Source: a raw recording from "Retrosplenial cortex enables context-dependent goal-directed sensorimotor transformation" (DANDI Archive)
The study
Thirsty head-fixed mice learn to lick for water within 1 s of a 3 ms single-whisker deflection, but only during one of two background noises, which alternate every 20 trials; licking after a 10 ms tone is always rewarded. The authors ask how context changes the flow of cortical activity from sensation to movement.

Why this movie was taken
One of many sessions imaging left dorsal cortex through the cleared skull; not chosen for its content. Awake female mouse PB174; jRGECO1a (mouse line inferred), brighter means more neuronal population calcium; single cells are not resolved. One dF/F panel, each pixel's 25th percentile subtracted, -4.5% (black) to +8.1% (white). No haemodynamic, motion or bleaching correction was applied for this clip, so blood volume and movement also alter brightness. 200 frames, 0-29.85 s, each averaging 15 raw frames (about 0.15 s); 27.8 µm pixels, enlarged 2x. Anterior right, lateral up, midline at bottom; top right corner outside the brain. Brown noise (whisker rewarded): whisker deflection 2.9 s (first lick ~3.4 s, water); no-stimulus trial 10.9 s (no lick response); whisker deflection 20.3 s (first lick ~20.9 s, water). Other movements unlisted. Approximate atlas positions (% from left, top): whisker S1 (36,42), whisker S2 (34,26), tongue/jaw S1 (61,41), tongue/jaw M1 (74,52), anterolateral motor (80,66), whisker M1/M2 (70,81), retrosplenial (43,90).

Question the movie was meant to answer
Does cortical brightness change around whisker deflections, licking and the no-stimulus trial, and if so where and when?

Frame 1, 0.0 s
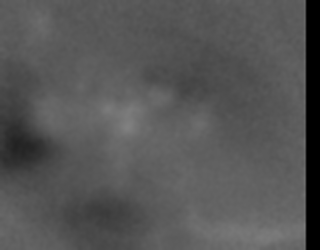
The system is the left dorsal cortex of an awake, thirsty mouse, where jRGECO1a reports calcium pooled over many neurons and their processes rather than single cells. Touch signals from a deflected whisker reach whisker S1 through brainstem and thalamus, and S1 exchanges signals with whisker S2 and whisker motor cortex. In other work on trained mice, activity then reaches frontal and tongue/jaw motor areas as licking is prepared and made. Brown noise now signals that a whisker deflection pays water, so the experiment probes how that context lets a brief touch become a lick.

The first deflection is 2.9 s away, and the cortex is in a quiet but uneven spontaneous state. Most areas lie near their own low baseline. Small, modestly brighter patches in and around whisker S1 suggest weak ongoing somatosensory activity, perhaps from whisking, though behaviour is not shown. Tongue/jaw and anterolateral motor areas show no strong focal activation. A far posterior region, probably visual cortex, and a posteromedial patch near retrosplenial cortex sit below baseline. Their neurons may be less active at this moment, but greater blood volume absorbing light could darken them too, since haemodynamics are uncorrected.

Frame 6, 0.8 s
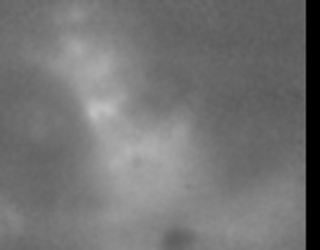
The somatosensory cortex breaks into a broad burst of activity about two seconds before any whisker deflection, so the trial stimulus cannot be the cause. A posterior patch, probably visual cortex, brightens first and fades by 0.6 s, while a small focus at the posterior edge of whisker S1 persists and strengthens. Cortex medial to whisker S1, probably limb and trunk S1, then lights up at 0.6 s. By 0.8 s a band runs laterally past whisker S2, with a weaker rise toward whisker M1/M2.

Recruitment of body and whisker areas together suggests an unlisted movement such as whisking or a limb adjustment, although a spontaneous cortical wave is also possible. Tongue/jaw motor and anterolateral motor areas stay comparatively dim, which gives no sign of licking.

The dark posterior and posteromedial patches largely recovered within 0.3 s. That is fast for blood volume and makes low neuronal calcium the likelier explanation for them.

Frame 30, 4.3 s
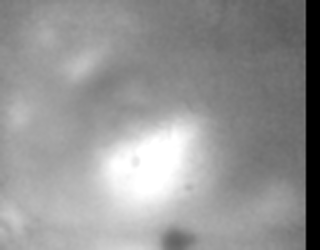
The cortex settles after the early burst, then carries a rewarded touch from whisker areas to body and tongue/jaw areas before the first lick, and ends in a stronger body-sensory surge. By 1.4 s the burst has faded, leaving only weak somatosensory foci and a modest, fluctuating visual signal until the touch.

At 3.0 s, about 0.1 s after the deflection, two foci appear in whisker S1 and near S2, as expected from thalamic touch input. By 3.1-3.3 s limb and trunk S1 has risen about 5%, and tongue/jaw S1, tongue/jaw M1, anterolateral and whisker motor cortex about 3%. This precedes the recorded first lick (~3.4 s), so lick preparation or early jaw and body movement is likelier than drinking feedback; other whisker-trained mice move tongue and jaw before licking (PMC8285666). Visual cortex meanwhile drops by about 3% at 3.3 s, too fast for blood volume alone, so inhibition or withdrawn input may contribute.

By 3.8 s most activity has subsided. From 4.0 s limb and trunk S1 surges again, reaching the display ceiling by 4.3 s while tongue/jaw areas stay much dimmer, so limb or postural movement during drinking is likely, though no behaviour is shown.

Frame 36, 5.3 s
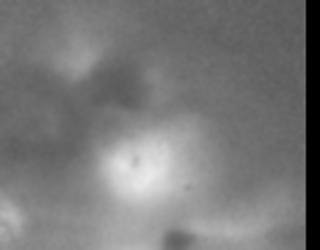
Limb and trunk S1 stays strongly active for most of a second, then its activity contracts while most surrounding cortex quiets. The whole region holds near the display ceiling until about 4.8 s and its core until 5.1 s, longer than one brief input would probably produce, so sustained or repeated limb and postural feedback is likely. The anterolateral part, probably forelimb S1, fades first. The posteromedial core, probably hindlimb S1, outlasts it and briefly brightens at 5.1 s as cortex behind it keeps dimming, which hints at renewed local input. By 5.3 s it too is weakening.

Posterior cortex, probably visual, and a zone between whisker S1 and S2 darken progressively. This may be arousal-related activity subsiding, but blood volume rising a second or two after activation would also darken them. A posterolateral patch behind S2, possibly auditory, and medial frontal cortex remain modestly bright. Tongue/jaw and anterolateral motor areas stay dim, so any continued drinking has no obvious focal signature here.

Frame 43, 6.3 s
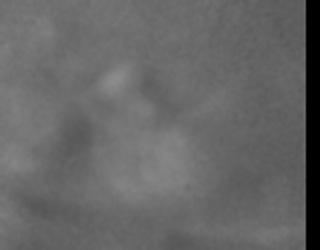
The limb and trunk S1 activation finally ends, probably as body movement stops or its sensory feedback weakens. The region stays strongly active until 5.7 s, fades through 6.2 s, and is close to its surroundings by 6.3 s. That last step seems abrupt for calcium unbinding from jRGECO1a, and midline cortex dims with it, so uncorrected movement or blood-volume change may add to it. The brief dip at 5.4 s also spans midline areas and need not be a pause in local firing.

The balance shifts within the region: probable forelimb S1, anterolaterally, is at least as bright as the hindlimb core by 6.2 s, so the earlier impression that it simply faded first was incomplete.

The possible auditory patch fades after 5.6 s. A small focus appears between whisker S1 and S2 from about 6.0 s, where cortex had been dark. With no deflection here, self-generated whisking is a plausible source. Tongue/jaw and anterolateral motor areas remain dim.

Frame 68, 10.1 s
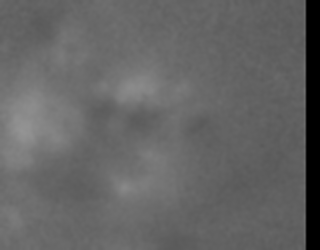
With no stimulus, the cortex alternates between visual and body-sensory activity. Posterior cortex, probably visual, brightens from about 6.5 s, peaks at about 7.5 s and weakens by 8.9 s. No visual stimulus is listed, so spontaneous or arousal-related activity is likely.

Near tongue/jaw S1, a dark patch at 6.9 s gives way to a small bright focus at 8.1 s, perhaps from jaw, lip or tongue movement, and the area is dark again by 8.9 s.

At 9.2-9.3 s whisker S1 and S2 rise by about 3% together with a stronger burst in limb and trunk S1 (to about 5.5%) and a milder one along the midline. This pattern closely repeats the burst at 0.8 s, so whisking with a body movement, or a recurring spontaneous event, is plausible. It also shows that joint whisker and limb activation does not require a deflection. By 10.1 s only weak foci remain, including one in probable hindlimb S1, so this burst is briefer than the post-reward one. Its recurrence six seconds after the first lick weakens the idea that drinking specifically drives limb S1.

Visual activity, low at 9.5 s, has returned by 10.1 s, probably too quickly for blood-volume recovery alone.

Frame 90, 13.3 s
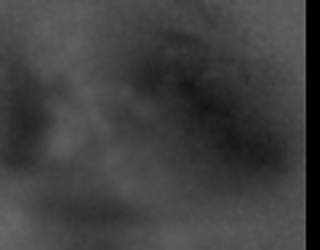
Without a deflection, the cortex shows no broad activation like that at 3.1 s. Whisker S1 and nearby somatosensory cortex are already active at 10.7 s, as is a possible auditory patch, so spontaneous activity or whisking probably drives them. At 11.1 s, 0.2 s into the no-stimulus trial, both have weakened. This contrast supports a link between the earlier response and touch, but it is only one trial.

A small focus near tongue/jaw S1 at 11.7 s could reflect orofacial movement without a lick. Visual cortex then falls well below its surroundings by 12.3-12.8 s, while limb and trunk S1 and medial frontal cortex rise moderately at 12.8 s, perhaps with another movement.

By 13.3 s most of the cortex has dimmed, deepest in a band from anterior somatosensory cortex through tongue/jaw S1 and M1. Reduced firing is possible, but uncorrected blood-volume change or brain movement could produce such a widespread drop, so it cannot be read as motor inhibition.

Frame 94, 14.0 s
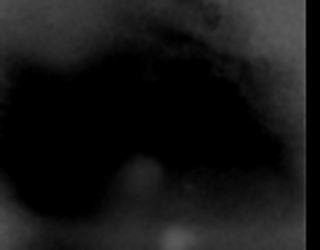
Most of dorsal cortex drops into a deep signal trough, but firing need not explain all of it. The decline first deepens anteriorly: by 13.7-13.8 s, a zone from anterior somatosensory cortex through tongue/jaw S1 and M1 reaches the display floor, while posterior cortex, including probable visual areas, holds up better. Between 13.8 and 14.0 s, whisker S1, much of S2 and the visual region also fall below that floor, hiding the trough's true depth.

A synchronized pause in firing, as seen in other work during quiet wakefulness, could contribute to the earlier anterior dimming. The last step is too fast for a blood-volume change alone. Cortex near the midline and the far lateral margin falls by less than 1% in that step, so a uniform light change cannot explain it, although uncorrected brain movement may add to it. Probable hindlimb S1 is relatively spared, perhaps by residual local activity. The trough comes three seconds after the no-stimulus trial began, so it is unlikely to be a direct response to it.

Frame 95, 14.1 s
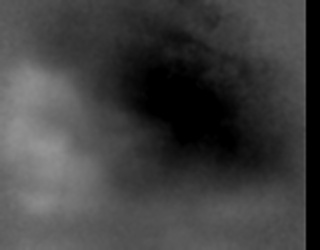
Posterior cortex recovers abruptly, probably because neurons in and around visual cortex resume firing together after the trough. In about 0.15 s this region climbs from below the display floor to the brightest signal in the field. Whisker S1 and S2 recover only partly, and tongue/jaw S1 and nearby tongue/jaw M1 stay at or near the floor, as they have for about half a second.

A synchronized pause followed by rebound firing, known from other work in quiet wakefulness, would fit, since jRGECO1a rises faster than it decays. Blood volume cannot reverse this quickly. The frontal midline recovers by only about 1.5% and the far lateral margins by less than 1%, against at least 7% in visual cortex, so a uniform light change does not explain the rebound, but brief brain movement remains possible for both the last drop and this recovery.

The longer anterior deficit may instead combine low activity with raised blood volume. No listed stimulus or lick accompanies the rebound, so it is best read as spontaneous or linked to unlisted movement.

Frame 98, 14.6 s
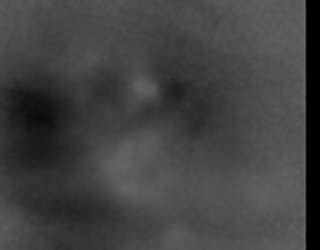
The rebound moves through the cortex as an ordered wave rather than a uniform recovery. Probable visual cortex, brightest at 14.1 s, is already weakening by 14.3 s, when activity has shifted medially into retrosplenial cortex and forward along the midline toward medial frontal areas. That band then dims. By 14.6 s visual cortex has fallen well below its surroundings and cortex around retrosplenial has darkened, while limb and trunk S1 keeps modest activity. This staggered sequence favours a spontaneous travelling wave, with firing waning behind it, over a single brain movement, though unlisted behaviour could contribute.

The silent somatosensory zone recovers from its edges inward, last beside tongue/jaw S1, probably as surrounding inputs re-engage it. Within about 0.45 s tongue/jaw M1 regains most of its deficit, but tongue/jaw S1 still sits about 2% below baseline, so raised blood volume could explain at most the slower remainder. A small focus at the anterior edge of whisker S1 at 14.6 s may reflect whisker or snout input.

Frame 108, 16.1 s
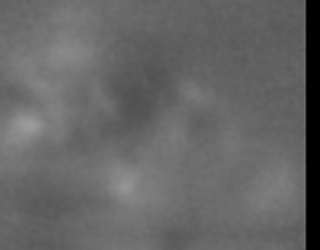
Visual cortex enters a deep quiet phase after its rebound, then re-engages as somatosensory activity shifts around it. The probable visual region falls below the display floor at 14.8 s, eases slightly, and deepens to the floor again at 15.5 s, while retrosplenial cortex recovers by 14.8-15.0 s. A regional pause in firing fits this sharply bounded, pulsing trough better than brain movement; increased blood volume after the rebound could deepen it. The trough shrinks by 15.6 s, its interior recovers before part of its rim by 15.8 s, and a bright focus forms there by 16.1 s, perhaps through renewed thalamic or local input.

Within whisker S1, a focus strengthens at 15.3-15.6 s, then gives way to a faint arc around a dimmer patch at 15.8 s, suggesting outward-spreading activity. A focus also appears near tongue/jaw S1, while limb and trunk S1 dips before its probable hindlimb part brightens at 16.1 s. The accompanying widespread rise could reflect arousal or movement; no stimulus is listed.

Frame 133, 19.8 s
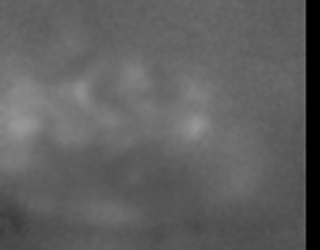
The cortex goes on trading activity between body-sensory and visual areas in the seconds before the next deflection, so none of this is a touch response. The visual re-engagement noted at 16.1 s is short-lived. By 16.6 s most of the cortex has dimmed, leaving small foci in and around whisker S1. At 17.2 s activity spans whisker S1 to limb and trunk S1 while visual cortex is depressed; limb S1 peaks at 17.7-17.9 s and its probable hindlimb focus persists at 18.0 s. Whisking with a limb or postural adjustment is plausible.

From 18.2 s the balance reverses: limb S1 quiets, and visual cortex rises to a plateau at 19.2-19.5 s. Cortex anterior to whisker S1 is strongly active until 18.5 s, then drops into a trough by 18.6 s. That trough splits around a recovering centre by 18.9 s; its anterior part lies nearer tongue/jaw S1 by 19.2 s, while its posterior part fades. A pause in firing spreading outward from the burst site, with recovery behind it, would fit.

By 19.8 s the trough has largely filled, and foci around whisker S1 and S2 and just medial to tongue/jaw S1 are active. The latter could reflect orofacial movement. The coming touch will therefore reach an already active somatosensory cortex.

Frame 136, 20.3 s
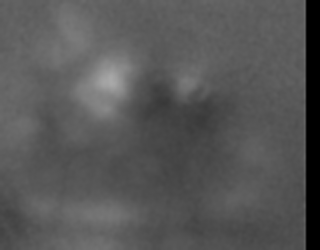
The cortex reaches the second deflection with whisker areas active and neighbouring areas falling quiet. Activity medial to tongue/jaw S1 at 19.8 s shifts laterally through it by 20.0 s, then contracts to a weak lateral remnant. A trough forms medial to this activity at 20.1 s and by 20.3 s lies beside tongue/jaw S1 and between it and whisker S1. This order fits a spontaneous travelling wave with firing waning behind it, though jaw or snout movement could have driven the focus.

Between whisker S1 and S2, diffuse activity condenses into a focus by 20.1 s, so it began before the touch and may reflect whisking or spontaneous firing. By 20.3 s it is stronger and extends into whisker S1. Because this frame's averaging window overlaps the deflection, early touch input might contribute, but the two cannot be separated. Probable visual cortex dims, and no broad response like that at 3.1 s has appeared yet.

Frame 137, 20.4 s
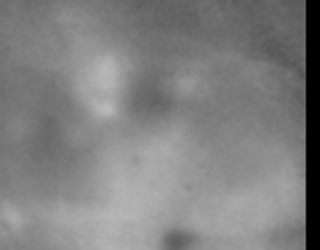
The cortex now gives a broad response to the rewarded touch, repeating the start of the first response. Within 0.1-0.25 s of the deflection, and roughly 0.5 s before the first lick, calcium jumps by about 4% across limb and trunk S1, retrosplenial and midline cortex, and medial frontal cortex including whisker M1/M2. Its absence at the same delay in the no-stimulus trial strengthens the link to touch, although a startle or body movement could still drive it.

The pre-existing whisker activity resolves into two foci, one near S2 and one in whisker S1, the same pair seen at 3.0 s. The added signal, about 2-3%, is similar to the first touch's, so the brighter foci here mainly reflect activity already present when thalamic touch input arrives. Tongue/jaw M1 and anterolateral motor cortex rise by about 2.5%, and the trough between whisker S1 and tongue/jaw S1 persists, so activity is not specifically concentrated in licking areas yet.

Part of the midline and frontal rise may be optical, since smaller positive signals occur there in calcium-insensitive tdTomato mice (PMC8285666).

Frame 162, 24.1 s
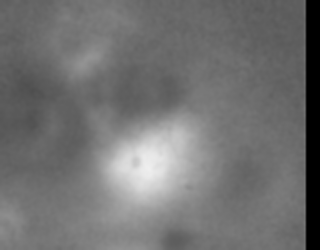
The cortex shifts from touch to lick preparation and drinking, then to repeated body-sensory activity. By 20.6 s tongue/jaw S1 is already a strong focus and tongue/jaw M1 and anterolateral motor cortex have risen to about 3%. This precedes the recorded first lick by about 0.3 s, so oral contact cannot start it; preparation or early jaw movement is likelier, with tongue contact sustaining it through 21.8 s. Whisker foci collapse over the same 0.3 s and whisker S1 sinks into a trough, as its brief input ends and inhibition probably follows. Visual cortex drops sharply at 20.7 s, as at 3.3 s, about 0.4 s after each touch. Sharp bright midline and posteromedial edges suggest brain movement or blood also alters signal there.

Limb and trunk S1, active with the touch, dips by 21.3 s. It then fires in two bouts near the display ceiling, peaking at 22.5 s and from 23.3 s to 24.0 s, as tongue/jaw activity fades. Recurrence after both rewards fits limb or postural feedback, but its delay from the first lick differs, so licking does not set its timing. A patch just behind whisker S2 brightens with both bouts from 22.4 s, as after the first reward, so it may be a body part of S2 rather than auditory cortex or whisking.

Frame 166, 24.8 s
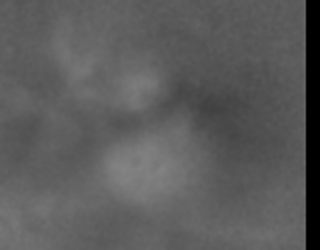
Limb and trunk S1 is shutting down after its sustained burst, probably as body movement stops or its sensory feedback wanes. The probable hindlimb core weakens by 24.3 s just as the probable forelimb part reaches its peak. Both then fade together, and by 24.8 s the region is only modestly above its surroundings. This smooth decline over about half a second fits jRGECO1a decay after firing drops, without the abrupt last step seen at 6.3 s.

The focus near whisker S2 gains a second, more medial part at 24.4 s, and both then weaken. By 24.8 s a new focus occupies the cortex just anterior to whisker S1, where a trough lay at 24.1 s. The trough narrows, and by 24.8 s it lies beside tongue/jaw S1, reaching toward tongue/jaw M1. This closer sampling supports the forward-moving pause suggested at 19.2 s, with recovering firing behind it, though whisker or snout input could instead drive the new focus.

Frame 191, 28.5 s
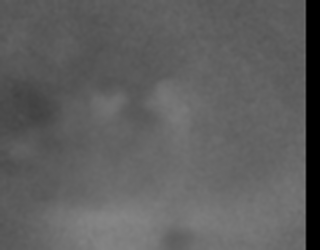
After limb and trunk S1 quiets, activity passes to visual and anterior somatosensory cortex, more than four seconds after the second rewarded lick. Probable visual cortex becomes strongly active by 25.4 s, weakens at 25.9 s, brightens again in several foci at 26.7 s, fades at 27.3 s and partly returns at 27.9 s. No visual stimulus is listed, so recurrent spontaneous or arousal-linked firing is likely; swings this fast are hard to explain by blood volume alone. Limb and trunk S1 joins the visual peak at 26.7-27.0 s with a brief rise of about 3%, less than half its post-reward level, again without any listed event.

Activity along the anterior edge of whisker S1 at 25.4 s gives way to a focus near tongue/jaw S1 by 25.9 s, and a similar forward shift follows between 27.3 and 27.9 s. This repetition fits forward-travelling waves, with a trough in whisker S1 at 26.7 s, although separate whisker and orofacial inputs remain possible.

By 28.5 s visual cortex is depressed while retrosplenial and midline cortex brighten, resembling the medial handover after 14.1 s, though movement may inflate the midline signal.

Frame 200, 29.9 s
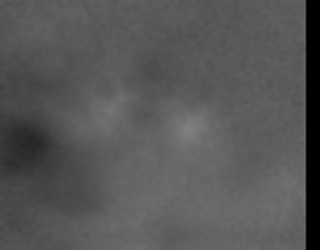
The recording ends with visual and somatosensory cortex cycling on their own, about nine seconds after the last listed lick. The retrosplenial and midline activity collapses by 28.9 s, while a focus forms in medial visual cortex just beside the trough. By 29.1 s activity has opened into a ring, and by 29.4 s it fills most of the region. The medial part, where firing began, then goes dark by 29.7 s while the lateral rim stays active; by 29.9 s that rim has faded and the trough has deepened. Silence starting near where activity started suggests local recurrent spread followed by inhibition or adaptation, as at 14-15 s.

Whisker S1 flares at 29.4 s and weakens, but a focus just medial to tongue/jaw S1 holds from 29.1 s to the end, unlike a passing wave. Sustained orofacial or forelimb input is plausible. Tongue/jaw M1 and anterolateral motor cortex stay without strong foci. Such strong spontaneous cycling limits what two touches and one no-stimulus trial can establish.

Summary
The dorsal cortex of this thirsty mouse combines brief task responses with strong self-generated activity. Before any stimulus, visual and body-sensory areas were already active (0.3-0.8 s). In known circuits, touch reaches whisker S1 via thalamus and spreads to S2 and motor cortex. Here both rewarded deflections were followed by two foci, in whisker S1 and near S2 (3.0 and 20.4 s), and by a calcium rise across limb, midline and frontal cortex. Tongue/jaw S1 and neighbouring motor areas joined before the recorded first lick in both trials (3.1-3.3 and 20.6 s), so preparation or early orofacial movement is a likelier trigger than oral contact. Limb and trunk S1 fired strongly again after both rewards (4.0-6.2 and 22.2-24.3 s), but also without one (9.2-9.5 s), so body movement is a likely drive. Between trials, most of the cortex fell into a trough (13.3-14.0 s), then rebounded from visual cortex toward the midline (14.1-14.3 s). Visual cortex was again cycling between activity and silence at the end (28.9-29.9 s).

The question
Yes, around both deflections, with limits on cause. Whisker S1 and S2 gain about 2-3% within roughly 0.1-0.2 s of touch (3.0 and 20.4 s). Limb and trunk S1 gains about 5%, and tongue/jaw and anterolateral motor areas about 2-3%, by 0.3 s, before licking. Visual cortex dips about 0.4 s after both touches (3.3 and 20.7 s). None of the rise occurs at these delays in the no-stimulus trial (10.9-11.3 s). Tongue/jaw activity continues through the second first lick to about 21.8 s but fades by 3.8 s after the first. In another session of this mouse, limb and tongue/jaw areas also rose before the first lick in a tone trial, so that part is not specific to touch. Three trials, strong spontaneous activity, unlisted movement and uncorrected brain motion and blood volume prevent firm attribution. About 0.15 s sampling cannot order the fast spread, and a single noise context cannot test context effects.

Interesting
1. Visual cortex repeatedly fires, then falls silent where it was active (14.1-14.8 and 28.9-29.9 s). Local recurrent spread followed by inhibition or adaptation could produce this. I am fairly confident of the pattern, less of the cause. Pupil and face video, haemodynamic correction and silicon-probe recordings would test it.

2. Limb and trunk S1 rises before the first lick and fires again, for a second or more, after both rewards, at different delays. It may report postural or forelimb movement rather than reward itself. Confidence is moderate, because a shorter burst occurs unrewarded at 9.3 s. Limb tracking and free water given without whisker touch would separate these.

3. The second touch arrives during whisker-area activity and gives brighter whisker foci (20.4 versus 3.0 s), yet the added signal is similar. Touch input may simply sum with ongoing activity rather than being amplified by it. Confidence is low, with two trials sampled at slightly different delays. Sorting many deflections by pre-touch activity and whisker motion would test it.

